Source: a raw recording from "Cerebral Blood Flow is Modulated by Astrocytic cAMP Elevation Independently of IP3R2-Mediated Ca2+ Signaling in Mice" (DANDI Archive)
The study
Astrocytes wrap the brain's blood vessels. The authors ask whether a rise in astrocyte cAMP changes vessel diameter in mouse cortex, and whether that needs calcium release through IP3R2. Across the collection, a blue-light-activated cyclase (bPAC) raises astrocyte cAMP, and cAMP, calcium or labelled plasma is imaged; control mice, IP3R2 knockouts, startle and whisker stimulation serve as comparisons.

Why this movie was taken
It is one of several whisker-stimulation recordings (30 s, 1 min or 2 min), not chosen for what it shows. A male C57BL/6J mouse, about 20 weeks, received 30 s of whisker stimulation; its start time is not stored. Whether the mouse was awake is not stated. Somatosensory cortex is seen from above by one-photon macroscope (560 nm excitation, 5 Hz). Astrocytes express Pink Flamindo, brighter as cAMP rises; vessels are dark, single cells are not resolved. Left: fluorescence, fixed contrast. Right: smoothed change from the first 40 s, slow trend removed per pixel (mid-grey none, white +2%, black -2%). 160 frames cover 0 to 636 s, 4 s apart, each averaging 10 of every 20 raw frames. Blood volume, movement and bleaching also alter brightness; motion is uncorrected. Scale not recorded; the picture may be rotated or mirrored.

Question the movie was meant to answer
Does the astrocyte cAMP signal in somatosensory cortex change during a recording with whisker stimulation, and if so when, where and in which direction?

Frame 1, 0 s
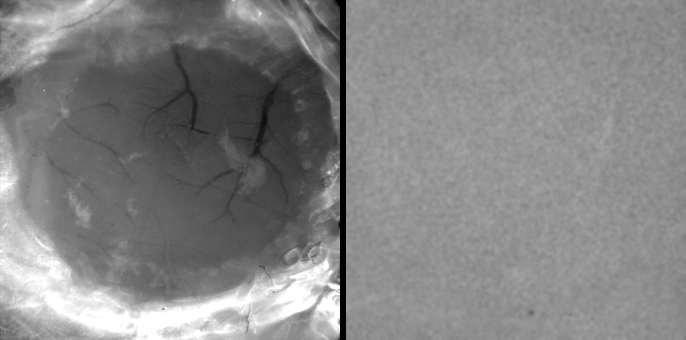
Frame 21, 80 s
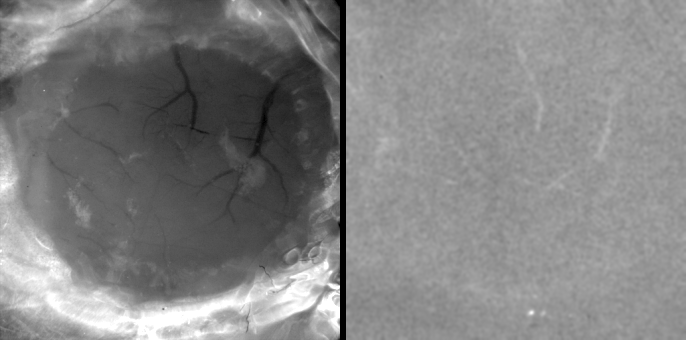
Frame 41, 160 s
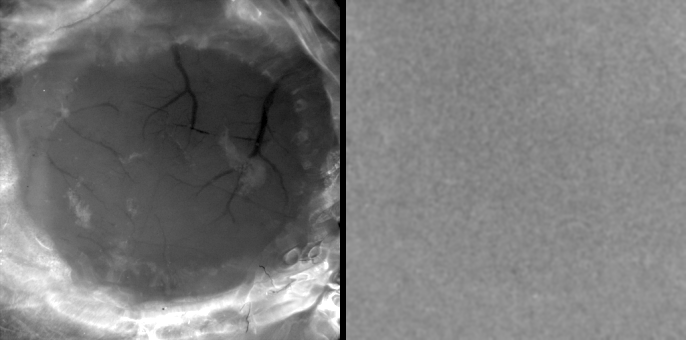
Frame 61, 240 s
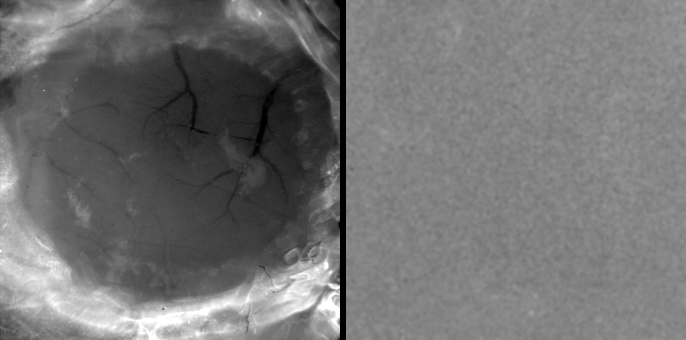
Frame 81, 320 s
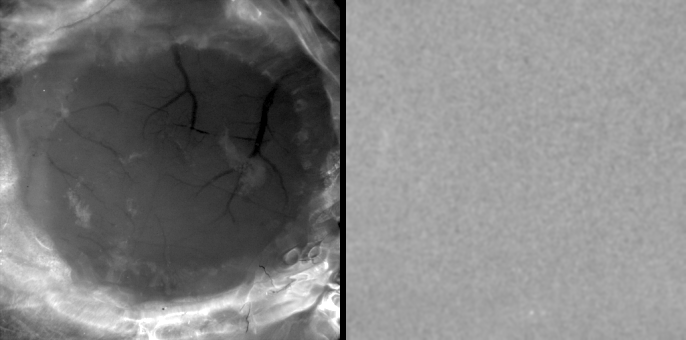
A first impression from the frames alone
Large surface vessels become paler, not darker, during probable whisker stimulation. The 72, 80 and 88 s frames show pale lines along both large vessels: clearest on the trunk at 72 s, and on both by 80 s. The notes put onset at 68 s and report the same timing in sister recordings, with duration scaling with the stimulus. Extra haemoglobin in a vessel should darken it near 560 nm, so paling needs lower blood content (narrowing or draining) or better-oxygenated venous blood. The field brightens at the same time. A camera offset would make dark vessels look relatively darker under a pure gain rise, so gain alone does not produce these lines. Whether calibre or oxygenation changed, and whether whiskers or arousal drove it, is inference.

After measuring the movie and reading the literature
Surface veins pale, then darken, around whisker stimulation
In six of six recordings the large dark vessels on the mouse brain surface become slightly paler about 68 seconds in, and in five of six they later turn darker for a sustained period, most likely because vein blood carries more oxygen while whisker stimulation raises blood flow, which is an expected blood effect rather than a cAMP signal.

Large surface vessels pale in six of six recordings, apparently two from each of three animals, at 68-72 s. In this movie the trunk, its neighbour and finer branches brighten relative to adjacent cortex until about 90 s, then darken. The effect is about 0.1% in trunk contrast.

The named movie is the weakest case. Its dark structures exceed bright ones by only 1.5 null sd, and texture outside the window also loses contrast. Haze or focus could therefore supply about half of it. In the other five recordings the excess is 2.9-8 null sd, so the vascular reading rests on them. Movement is at most about 0.02 px through the event. A larger whole-field flash at 316-328 s leaves no trunk line here, though 437 shows some response to it. The step is also present without detrending in six of six, and averaging only limits its timing.

A sustained later darkening occurs in five of six: from 100-116 s for 30 s stimuli, 132 s for 1 min and 188 s for 2 min; the other 1 min recording fails the criterion. The stimulus trigger is not stored, so a start just before 68 s is inference, and no unstimulated recording was available.

The likeliest cause is ordinary and untested directly: when flow rises beyond oxygen use, veins carry better oxygenated blood, which absorbs less at 560 nm and near 590-620 nm (established knowledge); afterwards they darken. The paling has the vessel's own profile, and a shallower vessel of fixed width fits better than a narrower one in six of six, but that test loses power at 2-3 px blur. Narrowing or drainage keeps about 15%; brief draining-vein decreases are published for locomotion (PMC11931294). Arousal may contribute, since paling in the 2 min movie fades by 116 s. One animal's tissue patch darkens while veins pale; it was chosen after seeing the map.

The accompanying field rise is as large over the bright surround outside the window and should not be read as cortical cAMP.

The first reader was right about paling and in listing oxygenation, left calibre open, and was only partly right about duration scaling.

The source paper could not be reached and the record does not mention the effect. Haemoglobin effects on widefield fluorescence and oxygen overshoot are known (PMC11177117; PMC12119086). What is new is only the instance: a caution that uncorrected Pink Flamindo signals in these six recordings contain a time-locked blood component.

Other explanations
1. Narrowing or draining of veins (lower total haemoglobin): about 15%. For: draining-vein HbT falls at locomotion onset (PMC11931294). Against: that fall is brief and an increase follows; the depth-only fit wins in 6 of 6 at blur up to 2.5 px. Not excluded: at 3 px narrowing fits almost as well in 4 of 6, and planted narrowing is recovered in only 14-64% of null windows; in 435 recovery is already 50% at 2 px.
2. General contrast loss (haze, focus, additive light): about 10% as the whole cause, and possibly about half of the main movie's effect. For: surround texture and bright structures lose contrast too. Against: dark structures exceed bright ones by 2.9-8 null sd in the other 5; later sign reversal with almost no bright-structure change in 442 and 435; the flash gives no trunk lines in the main movie. The flash is not a clean blank everywhere: in 437 core minus flank is +0.078 and the dark slope 0.58, and the 442 flash beta is 0.40.
3. Arousal or startle as driver of the same haemodynamics: about 25%, not exclusive of oxygenation. For: abrupt onset, early fading, many vessels. Against: darkening is later for longer stimuli (5 of 6).
4. cAMP rise around vessels: under 5%. Against: reversal to darkening, absorption-shaped profile, and slow published astrocyte cAMP responses (PMC6981284).
5. Motion, bleaching or processing: under 3%.

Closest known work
Nearest opened: PMC11177117 (passages). Widefield red fluorescence excited at 560/14 nm, whisker-pad air puffs, HbO/HbR/HbT measured; states that the haemodynamic response raises net blood oxygenation and that haemoglobin modulates fluorescence within the blue-green range. Same stimulus type and excitation band; differs in indicator (calcium) and duration (2 s), and no passage seen describes paling veins. Left as new: only the instance, vein-shaped paling and later darkening in Pink Flamindo recordings with 30 s to 2 min stimulation.
PMC11931294 (opened): brief HbT decrease in large draining veins at locomotion onset. Same vessel class and direction; differs in trigger, duration and method.
PMC12119086 (passages): activity-independent GFP changes of about 1% from haemodynamic occlusion, oxygenation named as a contributor, vessel-like patterns. Same artefact class; mainly two-photon GFP, attributed largely to calibre.
PMC6981284 (passages): two-photon Pink Flamindo in astrocytes; same sensor, no vessel effect in passages seen.
PMC7495356 (passages): whisker stimulation imaged at 532 nm for blood volume; cites Vanzetta 2005 (compartment-resolved oximetry), which was not opened.
PMC6893036 (passages): locomotion and cortical oxygenation; no venous paling in passages seen.

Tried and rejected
Motion, stray light and gain, and detrending as sole causes. First width-versus-depth fit used an incomplete cylinder model and gave mixed width signs; replaced by a cylinder template with block bootstrap and blurred-cylinder spike-ins. General contrast loss was tested by splitting dark and bright structures: rejected as sole cause in 5 of 6, not excluded in the main movie. Arteries darkening beside veins were looked for by eye in pooled maps and not clearly found. Duration scaling is partly right: later darkening scales in 5 of 6; decay of paling to a quarter (92-100 s for 30 s, 124-128 s for 1 min, 116 s for 2 min) does not scale at 2 min. Two last searches were refused; PMC2760073 and PMC1941661 could not be opened.

